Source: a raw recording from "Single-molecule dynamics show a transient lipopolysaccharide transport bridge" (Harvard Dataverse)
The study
The authors follow single dye-labelled subunits (LptA, B, C, D or E) of the machine that carries lipopolysaccharide from the inner to the outer membrane of bacteria (inferred to be live Escherichia coli), under several perturbations with controls.

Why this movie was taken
It is one of many fields, not chosen for what it shows, collected to track labelled LptC, the inner-membrane-anchored subunit, with LptC(G153R), a mutant with disrupted LptA binding, induced by arabinose (concentration unknown) or uninduced. This is an induced field. Yellow to white: labelled LptC by TIRF, which lights only the cell side next to the coverslip; the file name suggests a JF dye, exact dye unknown. Blue: cell bodies from one inverted phase-contrast still taken about 25 s earlier, repeated in every frame, possibly offset. One 30.7 µm square crop, 0.080 µm per pixel; 150 frames, 0.10 s apart, 0 to 15.2 s of a 51 s recording. No stimulus during the movie. Smoothed, static background subtracted, fixed contrast, brightest objects saturated, no bleach or drift correction. Spots may vanish by bleaching, blinking or leaving the lit zone; some may be dye on the glass. Brightness and spot counts are not comparable between movies.

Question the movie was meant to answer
How do labelled LptC molecules move, if at all, in cells where LptC(G153R) has been induced?

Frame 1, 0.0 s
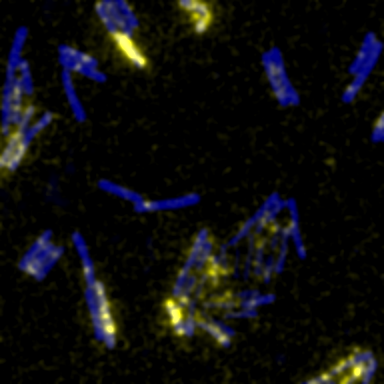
These rod-shaped cells, inferred to be live *E. coli*, must move lipopolysaccharide from the inner membrane, where it is finished, to the outer membrane, where it forms a permeability barrier. In work elsewhere, the ATP-driven LptB2FG complex extracts it and passes it to LptC, which is held in the inner membrane by one helix and reaches into the periplasm. LptA then links LptC to LptD/E in the outer membrane, forming a protein bridge. An LptC locked into a bridge should be nearly immobile, because outer-membrane proteins barely diffuse, while an unbridged one should wander along the inner membrane. G153R weakens the LptA contact, so inducing it asks whether labelled LptC is held or free.

At the start, the cells lie as single rods, side-by-side groups and one larger microcolony. They carry very unequal amounts of visible LptC: one rod is saturated along its length, while close neighbours show only one or a few faint spots. That probably reflects uneven expression or dye labelling, or uneven contact with the lit zone. In crowded cells molecules overlap, so the sparse cells should give clearer tracks. One frame cannot separate bridged from diffusing LptC, and some spots could be dye on the glass.

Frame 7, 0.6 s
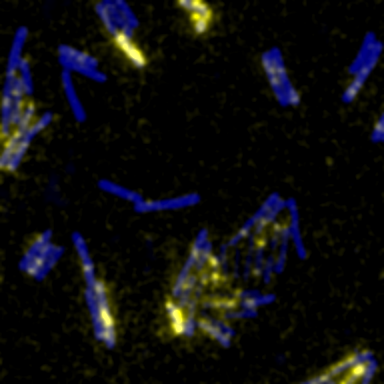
Labelled LptC seems to behave in two ways. In the paired rods at the centre, which carry little label, one LptC spot stays near the cell junction for about half a second, dims and is almost gone by 0.6 s. An LptC wandering freely in the inner membrane would be expected to shift visibly in that time, so this one is probably held, perhaps in a bridge. Its loss could be bleaching, blinking or departure from the lit zone, and a dye stuck to the glass would look the same.

In the microcolony, by contrast, the LptC pattern rearranges between successive 0.1 s frames, while the heavily labelled cell at its edge stays bright overall. Some molecules there are probably diffusing, but overlap and blinking prevent following individuals. Bridged and unbridged LptC may therefore coexist. How G153R contributes remains open, since it is not stated whether the labelled copy itself carries the mutation.

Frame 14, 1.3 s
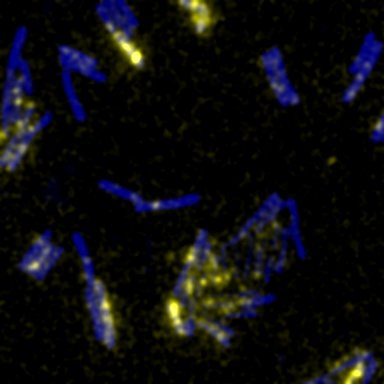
Labelled LptC still shows both slow and fast behaviour, and one earlier reading needs correcting: the LptC in the central paired rods was not lost at 0.6 s. A spot is back by 0.7 s and persists to 1.3 s, so the dimming was probably a blink or brief defocus, although a second molecule could have arrived. It returns about 0.4 µm farther along the same rod and is about 0.7 µm from its 0.0 s position by 1.2 s. A locked bridge should not travel that far, so slow inner-membrane diffusion now fits better than holding. In the microcolony, another spot appears partway along a tall rod and stays put from about 0.9 to 1.3 s.

In heavily labelled cells, LptC redistributes faster. The long rod beside the microcolony loses its bright patch between 0.8 and 1.0 s, leaving a row of dimmer spots, one of which brightens again at 1.1 s a little nearer the far pole. The bright edge cell's peak shifts toward its other end. Probably several molecules are diffusing there, though blinking or bleaching of overlapping dyes could mimic this.

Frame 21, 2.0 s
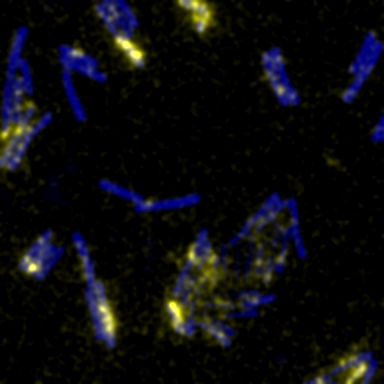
The LptC in the central paired rods now looks less firmly held than I first suggested. It stays almost in place from 1.3 to 1.6 s, then dims and shifts about 0.4 µm toward the cell junction by 1.8 s, ending roughly 0.6 µm away at 2.0 s and within 0.1 µm of where it was at 0.0 s. An LptC locked into a bridge to the outer membrane should not wander out and back in this way, so this one is probably diffusing slowly along the inner membrane. One molecule going dark as another lights up would look the same, but the intermediate positions make a single moving molecule likelier.

In the small square cell cluster, an LptC instead brightens abruptly near one cell end and holds its position from 1.8 to 2.0 s, close to a spot seen there at 1.3 s. It may be bound, or stuck dye. In the long rod, the brightest LptC signal shifts from mid-cell toward the far pole, probably through diffusion of several molecules, though blinking could contribute. Held and mobile LptC thus still seem to coexist.

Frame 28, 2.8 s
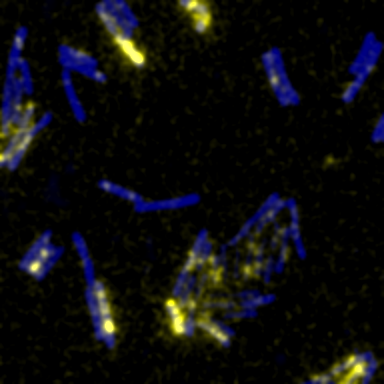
LptC in the heavily labelled cells resolves into foci that last several frames, so some molecules there are probably held rather than all diffusing. In the edge cell of the microcolony, the LptC peak separates by 2.4 s into two foci near opposite ends, and both persist to 2.8 s. In the long rod, two foci stand out from about 2.1 s. The mid-cell one fades by 2.7 s, while the one nearer the far pole remains. In the square cluster, the LptC near a cell end has stayed within about 0.3 µm since 1.8 s, strengthening the case for a bound molecule, though stuck dye is still possible.

In the central pair, LptC remains near the junction until 2.2 s and fades by 2.4 s, while another spot is already visible from 2.1 s at the far end of the neighbouring rod, more than 3 µm away. Both are present together, so the second is a different molecule and the first probably bleached, blinked or left the lit zone. This leaves intact the earlier sign that the first one wandered before it was lost.

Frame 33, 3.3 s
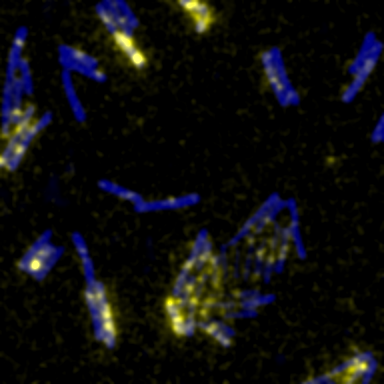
LptC in the square cluster now gives a clear case for a held molecule: its spot near one cell end has stayed put since 1.8 s, about 1.5 s in all, while a neighbouring spot has faded. A bridge to the outer membrane would hold LptC this way, but so would dye stuck to the glass. In the long rod, the focus near the far pole has also kept its place since about 2.1 s. A second focus beside it, distinct by 3.1 s, partly merges with it at 3.3 s without displacing it.

Elsewhere, clustering proves shorter-lived. In the microcolony's edge cell, the focus at one end persists, while the brighter one near the other end breaks up after 3.0 s into smaller, dimmer spots. My earlier reading of these foci as held was therefore too strong for that one: it may be mobile LptC overlapping by chance, or bound LptC since released or bleached.

The sparse central pair now shows LptC at several separate places at once, in both rods, so these must be different molecules. Without the uninduced cells, none of this mobility can be credited to G153R.

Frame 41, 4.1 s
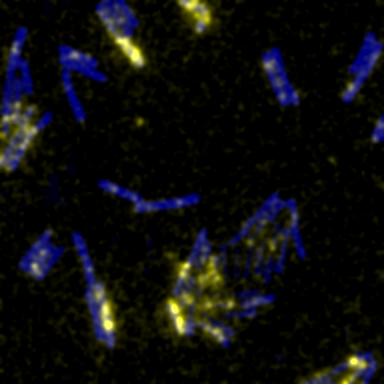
LptC in the sparse central pair can now be followed, and it moves slowly within each rod. In one rod a spot brightens at 3.4 to 3.5 s and then creeps about 0.7 µm toward the cell junction by 4.1 s; in the other, a spot seen throughout shifts a similar distance toward its own far pole. Because both are visible together, no LptC needs to cross between cells. Such steady travel suits inner-membrane diffusion better than a locked bridge.

The held candidate in the square cluster behaves differently. Its spot keeps its place and brightness to 3.8 s, then loses about half its signal within 0.1 s, leaving a weaker spot at the same site. So sudden a loss without displacement suits bleaching or blinking of one dye, and gives no evidence that a bridge came apart. Spots off the cells, one recurring at about the same place, show that stuck dye is a real alternative here.

In the microcolony's edge cell, the LptC focus near one end returns by 3.6 s, peaks at 3.7 s, then spreads into a streak by 4.1 s. In the long rod, two foci about 1 µm apart hold position from 3.6 to 4.0 s before partly merging, with the polar one still where it was at 2.1 s.

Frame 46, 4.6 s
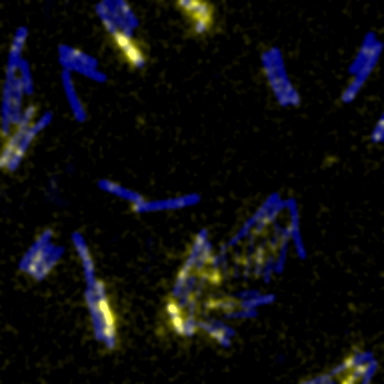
LptC keeps returning to the same places in some cells over this half second, which suggests local retention there rather than free wandering. Inside the microcolony, a spot brightens at 4.2 s, dims into a patch, flares at 4.5 s and weakens again, all within about 0.2 µm. A held LptC that blinks would do this, but so would successive molecules meeting there or stuck dye. In the sparsely labelled central pair, LptC stays within about 0.2 µm partway along one rod and merely dims at 4.6 s, while the LptC in the other rod continues its slow approach to the junction. A separate spot lights up at the junction itself from 4.4 s.

The edge cell's two foci, about 1 µm apart, mostly stay in position while their brightness varies, so I may have leaned too far towards mobile molecules there. In the long rod, the LptC peak instead shifts from near the far pole toward mid-cell, probably by diffusion of several molecules. Off the cells, one spot fades in place, showing that immobility alone does not prove a bridge.

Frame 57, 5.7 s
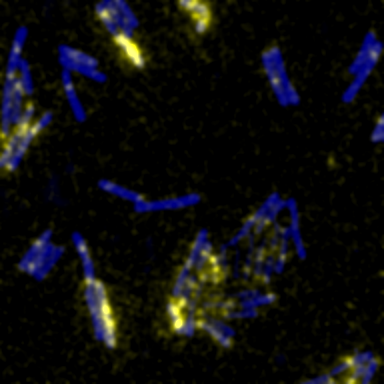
LptC lingers at one place in the sparsely labelled central pair: a spot at the cell junction brightens by 4.7 s, stays within about 0.2 µm, dims by 5.3 s and is gone at 5.5 s. It lies at the very end of a rod, about 0.7 µm from where LptC was seen at the start and around 2 s, so it does not show that one fixed site there captures LptC repeatedly. Partway along one rod, another LptC also stays nearly still through 5.5 s, although it had travelled to that place earlier. A mobile LptC that becomes temporarily bound or confined would do this; dye stuck to glass would not have arrived there.

In the edge cell, the LptC focus farther down the rod holds within about 0.2 µm throughout, while its partner dims, spreads and reforms. This favours at least one held molecule beside more mobile or blinking ones. In the microcolony interior, the recurrent focus stays bright until 4.9 s, then shifts about 0.6 µm by 5.2 s as a second spot lights up behind it, leaving a cluster by 5.3 s, probably through movement of several molecules.

Two off-cell spots also flicker back in place, so my 4.6 s inference of retention from recurrence alone was too generous: dye on glass does the same.

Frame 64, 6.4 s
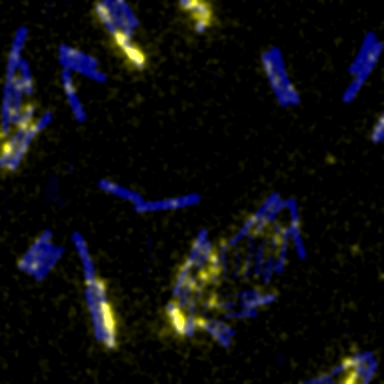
LptC in the heavily labelled cells pools and separates along the rods on a sub-second scale, which fits several mobile inner-membrane molecules better than one fixed set. In the microcolony's edge cell, the focus farther down the rod is compact until 5.9 s, then merges with signal beside it into one elongated patch that lasts from 6.1 to 6.4 s. The held molecule I proposed at 5.7 s can therefore no longer be singled out, though it may still lie within the patch.

The saturated rod beneath the small cell group does the opposite: its continuous streak resolves by 6.1 s into two foci about 1.8 µm apart, still present at 6.4 s. Diffusion with brief pauses could do this, but so could blinking or bleaching of overlapping dyes.

In the sparse central pair, a faint LptC spot lies partway along one rod at 5.8 s and again close by at 6.3 and 6.4 s. It lies near where an LptC had been followed since about 3 s, so a slowly moving molecule that blinks is a simpler reading than stuck dye, though a second arrival is possible. Another faint spot comes and goes near the far end of the neighbouring rod.

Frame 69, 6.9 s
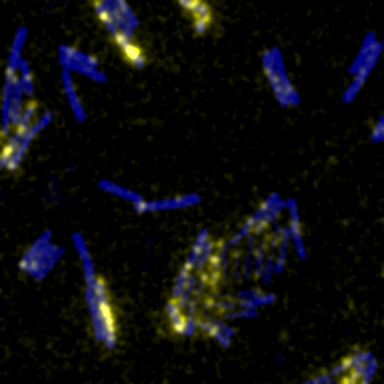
LptC returns to the junction of the central pair: a spot appears there at 6.7 s and stays within about 0.2 µm to 6.9 s. It is close to the site occupied around 5 s but about 0.5 µm or more from the earliest LptC seen in this rod, so it may be a mobile molecule passing through the cell end as readily as one retained there. Partway along the same rod, the faint LptC spot from 6.4 s drifts about 0.5 µm by 6.9 s, with varying brightness. That is more than stuck dye moves, and suits slow inner-membrane diffusion better than a held molecule.

LptC crowding in the bright cells is again temporary. The edge cell's elongated patch shrinks from 6.7 s to a dimmer focus near one end, with weaker signal alongside. In the saturated rod, the focus nearer the pole rounds up and shifts about 0.4 µm inward. Mobile molecules dispersing around a few slower ones would do this, but so would bleaching or blinking within overlapping groups.

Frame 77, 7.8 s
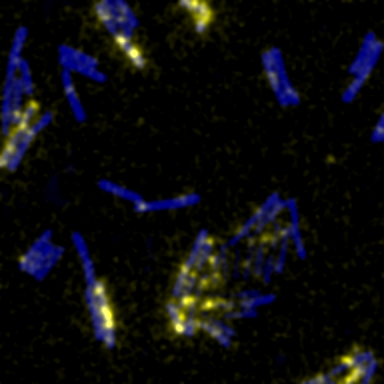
LptC now gathers inside the microcolony, in a row crossing the base of the tall cells and in line with the rods projecting beyond them, so it probably lies in one of those rods. A focus appears at one end of the row by 7.2 s, brightens in place until 7.4 s, lengthens at 7.7 s and lies about 0.4 µm farther along at 7.8 s. That fits LptC arriving, pausing and moving on, but blinking of overlapping dyes could do the same. A second spot, about 2 µm along, keeps its place throughout, so it is the better candidate for held LptC.

In the saturated rod, the focus near the pole stays within about 0.3 µm while dimming. Bleaching or blinking of slow molecules explains this better than dispersal, so I overemphasised mobility there at 6.9 s.

At the central pair's junction, LptC remains to 7.8 s, weakening at 7.4 s and recovering, consistent with a blinking held molecule or stuck dye.

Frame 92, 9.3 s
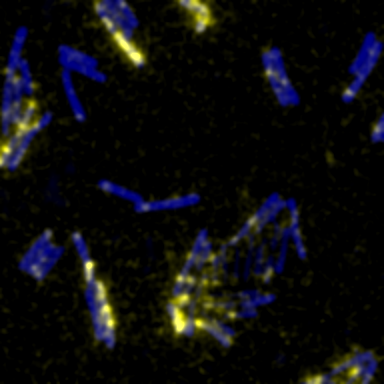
LptC in the central pair keeps moving slowly within each rod. In one rod, a spot seen from about 8.0 s moves roughly 0.7 µm toward that cell's far pole by 9.3 s. At the junction, LptC present at 7.8 s is nearly lost at 8.0 s, then seen from 8.1 to 9.3 s, shifting within about 0.4 µm. A spot off the cells keeps its place much more tightly over this interval, so these are more likely mobile inner-membrane molecules that blink than dye on the glass or LptC locked into a bridge.

In the microcolony row, the LptC focus I thought was moving is bright again at its starting place by 8.4 s, so separate molecules varying in brightness explain it better than one that travelled. The second spot keeps its place until about 8.8 s while dimming, suggesting held LptC that bleached or blinked.

LptC in crowded rods keeps regrouping. The long rod's main focus breaks into a dim row at 8.3 s, reforms near the same place by 8.6 s and is spread out by 9.3 s. A bright spot then appears in the thin rod adjoining it, probably LptC entering the lit zone or recovering from a dark state, rather than crossing between cells. The saturated rod's two foci rejoin into a streak.

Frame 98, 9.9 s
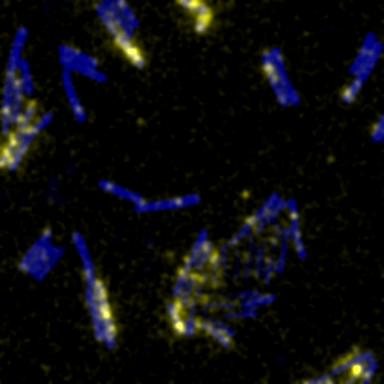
LptC is being retained in several places while its neighbours appear and vanish. In the long rod, two LptC foci persist, with the brighter shifting only about 0.4 µm as both dim by 9.9 s. A third appears above them at 9.7 s and is weak again by 9.9 s. In the microcolony's edge cell, the focus at the end stays put, but its partner is lost after 9.5 s. A few slow molecules amid faster or blinking ones would explain this.

The adjoining thin rod keeps its bright LptC spot through 9.4 s, then loses almost all of it within 0.1 s. Bleaching or blinking is more likely than dispersal, although fast departure is possible.

In the central pair, three LptC spots are now visible together. The one partway along one rod has been present faintly for some time and now brightens while drifting about 0.4 µm. The junction signal shifts about 0.7 µm from inside that rod back toward the abutting ends as it fades, and the third sits near the neighbouring rod's far end. Slow diffusion within each cell explains all three better than molecules held in place.

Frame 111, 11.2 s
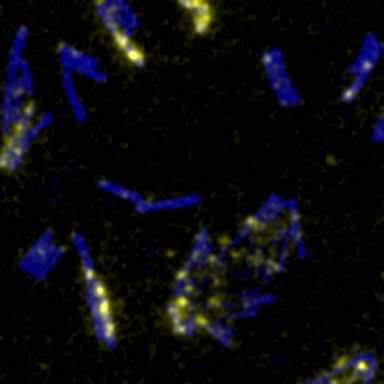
LptC signal at the microcolony's edge regroups over this second. The edge cell's long-lived focus at the end stays bright until about 10.5 s, then weakens, while a focus about 2 µm away brightens and keeps its place from 10.8 to 11.2 s. That focus lies where the base of the tall cells meets the edge cell, so it may belong to a neighbour; no molecule is seen crossing. The long rod similarly passes from a streak to one dominant focus and then three.

In the central pair, LptC partway along one rod persists to about 11.0 s before fading, and the junction signal weakens too. The LptC that had been moving along the other rod reaches its far pole by 10.8 s and then stays there, so the cell end probably now confines it. Inside the microcolony, another spot drifts roughly 0.5 µm along a crossing rod from 10.6 to 11.2 s, more consistent with slow diffusion than a locked bridge.

One off-cell spot still persists in place, so neither pole retention nor G153R can be inferred from immobility alone.

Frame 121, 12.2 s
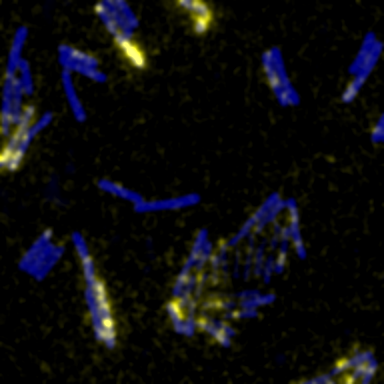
LptC inside the microcolony continues its slow journey along a crossing rod: the spot that had drifted before 11.2 s moves on by another 0.4 to 0.5 µm to 12.2 s, in small steps and always in the same direction. That is hard to produce with a locked bridge or stuck dye, and suits an inner-membrane LptC diffusing slowly.

In the central pair, LptC again pauses at the junction without staying: a spot appears there by 11.3 s, keeps within about 0.3 µm until 11.7 s and is gone by 11.9 s. A brief encounter with a partner would fit, but so would bleaching or blinking of a mobile molecule. At the neighbouring rod's far pole, LptC stays within about 0.3 µm until about 12.1 s.

Where the thin rod meets the long rod, LptC keeps its place until 11.7 s, then fades there by 12.2 s, more like bleaching or blinking than escape. In the long rod, the two dominant foci dissolve into a streak, while signal near the far pole persists and sharpens by 12.2 s. LptC in the edge cell concentrates into one elongated patch as its other end dims. The saturated rod passes from foci to a streak, back to foci and again to a streak, so mobile molecules or blinking seem likelier there than a stable cluster.

An off-cell spot also flickers in place and vanishes, so fading in place cannot mark bridge loss.

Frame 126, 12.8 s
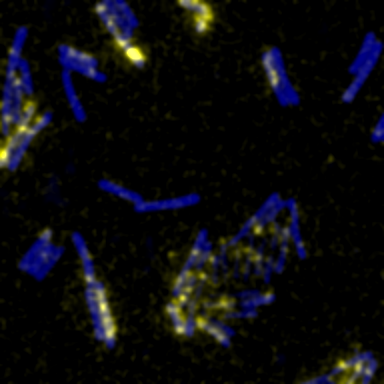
LptC in the brightest cells again shifts between streaks and foci within a few tenths of a second. In the saturated rod, the streak reaching toward the pole gathers by 12.5 s into one compact focus that lasts to 12.8 s, while the polar tip dims. Several mobile molecules pausing near one another would do this, but so would bleaching of those nearer the pole. In the microcolony's edge cell, the LptC patch at one end flickers through 12.6 s, then weakens as a focus appears almost 2 µm away at 12.8 s. No molecule is seen crossing, so recovery from a dark state or entry into the lit zone is at least as likely as fast diffusion.

In the square cluster, LptC stays at one cell end throughout, a candidate for held protein. However, a spot just outside the microcolony is distinct at 12.4 s and recurs at 12.8 s in the same place, as stuck dye would.

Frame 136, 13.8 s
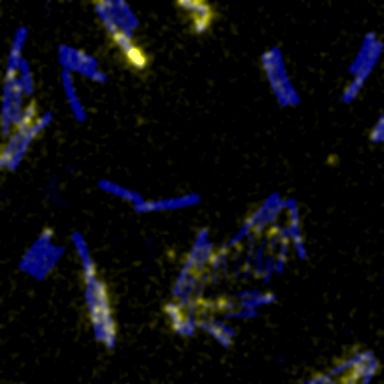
LptC in one of the rods lying across the microcolony now gives a better candidate for slow or held protein. A focus there stays within about 0.3 µm of one place from 12.8 to 13.8 s, sharpening at 13.3 s. It lies where the LptC that had been drifting along this rod was heading, so a mobile molecule may have been caught, or merely slowed, there; a second molecule already at that place would look the same. Another spot is distinct about 1.7 µm away by 13.6 s. Since the first persists, this is probably another molecule rather than one that moved.

In the long rod, the LptC peak lies near the far pole at 13.0 s, about 1 µm inward at 13.1 s, and back near the pole at 13.3 and 13.6 s. Fast diffusion is possible, but slow molecules blinking at two sites explain the return to one place at least as well. The edge cell's signal swings back to its other end by 13.3 s. The saturated rod's compact focus persists, so my preference at 12.2 s for mobile molecules there looks too strong.

Spots off the cells still recur in place, so stuck dye remains an alternative for isolated stationary spots.

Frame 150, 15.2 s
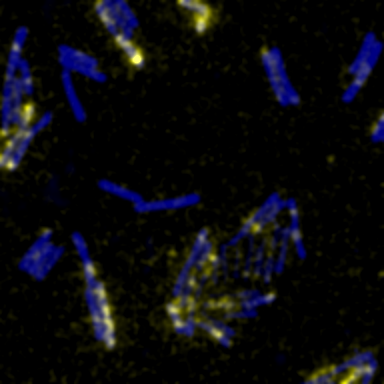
Several LptC molecules probably stay put for a second or more here, and crowded sites lose them without visible travel. In the rod across the microcolony, the focus held since 12.8 s and its partner about 1.8 µm away both stay within roughly 0.4 µm until 14.7 s, then give way to a dim streak by 15.0 s. Release from partners would do that, but so would blinking or bleaching. In the upper microcolony, another LptC spot keeps its place throughout while its brightness varies. The longest-held spot lies beside the tall cells in the microcolony interior: it has recurred within about 0.3 µm in nearly every frame since 0.0 s. A stable bridge would do this, but so would dye on the glass.

The edge cell's two foci are bright together at 14.5 and 14.7 s before both fade, so my "swing" between its ends at 13.8 s was more likely separate molecules varying independently.

LptC at the central pair's junction is gone by 14.3 s and has not clearly returned, though a faint spot shows farther inside one rod near 15.0 s. An off-cell spot flares in place at 15.0 s, so stuck dye remains possible. Held and mobile LptC probably coexist, but without uninduced cells G153R's effect cannot be judged.

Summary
These cells, inferred to be *E. coli*, must carry lipopolysaccharide to their outer membrane. In work elsewhere, LptC sits in the inner membrane and passes lipopolysaccharide to LptA, which completes a bridge to LptD/E. Bridged LptC should be nearly still and unbridged LptC should wander.

Labelled LptC is spread very unequally among cells from 0.0 s. In the sparse central pair, separate LptC spots are often visible in both rods at once, and each drifts slowly within its own cell: one goes out about 0.7 µm and back between 0.0 and 2.0 s, and another moves more than 1 µm to a far pole between 8.0 and 10.8 s. Other LptC stays put: a square-cluster spot from 1.8 to 3.8 s, which then loses half its signal in 0.1 s, and a spot in the microcolony interior that recurs at one site from 0.0 to 15.2 s. In crowded rods, streaks and foci replace one another within tenths of a second, so movement, blinking and overlap cannot be separated there. No lasting change in behaviour is evident over 15.2 s, though both the saturated rod and the edge cell dim.

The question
Yes, much of the labelled LptC moves, but slowly. In the central pair, spots typically shift 0.3 to 0.5 µm in 1 s, while a stuck off-cell spot shifts only about 0.1 µm. That is slower than a single-helix inner-membrane protein in other *E. coli* work (about 0.2 µm²/s in TIRF tracking; PMC4276291), and too fast for a locked bridge. Near-stationary LptC coexists with it, but retention is the less secure finding, because dye on the glass looks the same. Two uninduced fields of the dataset, followed in the same way, show no less movement (median about 0.10 to 0.12 µm² over 0.4 s, against 0.07 to 0.11 in two induced fields). So there is no sign here that G153R loosens LptC, but crowding differs and it is unknown which copy is labelled.

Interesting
1. Touching cells differ strongly in LptC signal: the saturated rod far outshines its neighbours at 0.0 s. Expression or dye entry may vary between cells, perhaps through differing envelope permeability. The difference is clear but its cause is a guess, and uneven contact with the lit zone could contribute. An independent expression reporter plus a permeability dye would test this.

2. In the saturated rod, a focus lies within about 0.3 µm of one site, just inside the pole, at 3.3, 6.4, 11.2 and 15.2 s. LptC may be retained there repeatedly, or the cell may lie closest to the glass. Confidence is moderate for recurrence and low for retention. Co-imaging LptD and a uniform membrane marker would help.

3. In a rod crossing the microcolony, LptC drifts about 1.5 µm in one direction from 10.0 to 12.6 s, and a spot then stays near the end of that path until 14.7 s. This could be a mobile LptC captured by partners as a bridge forms, or a second molecule already held there. Confidence is moderate for the drift and low for capture. Two-colour tracking of LptC with LptD or LptA would test it.

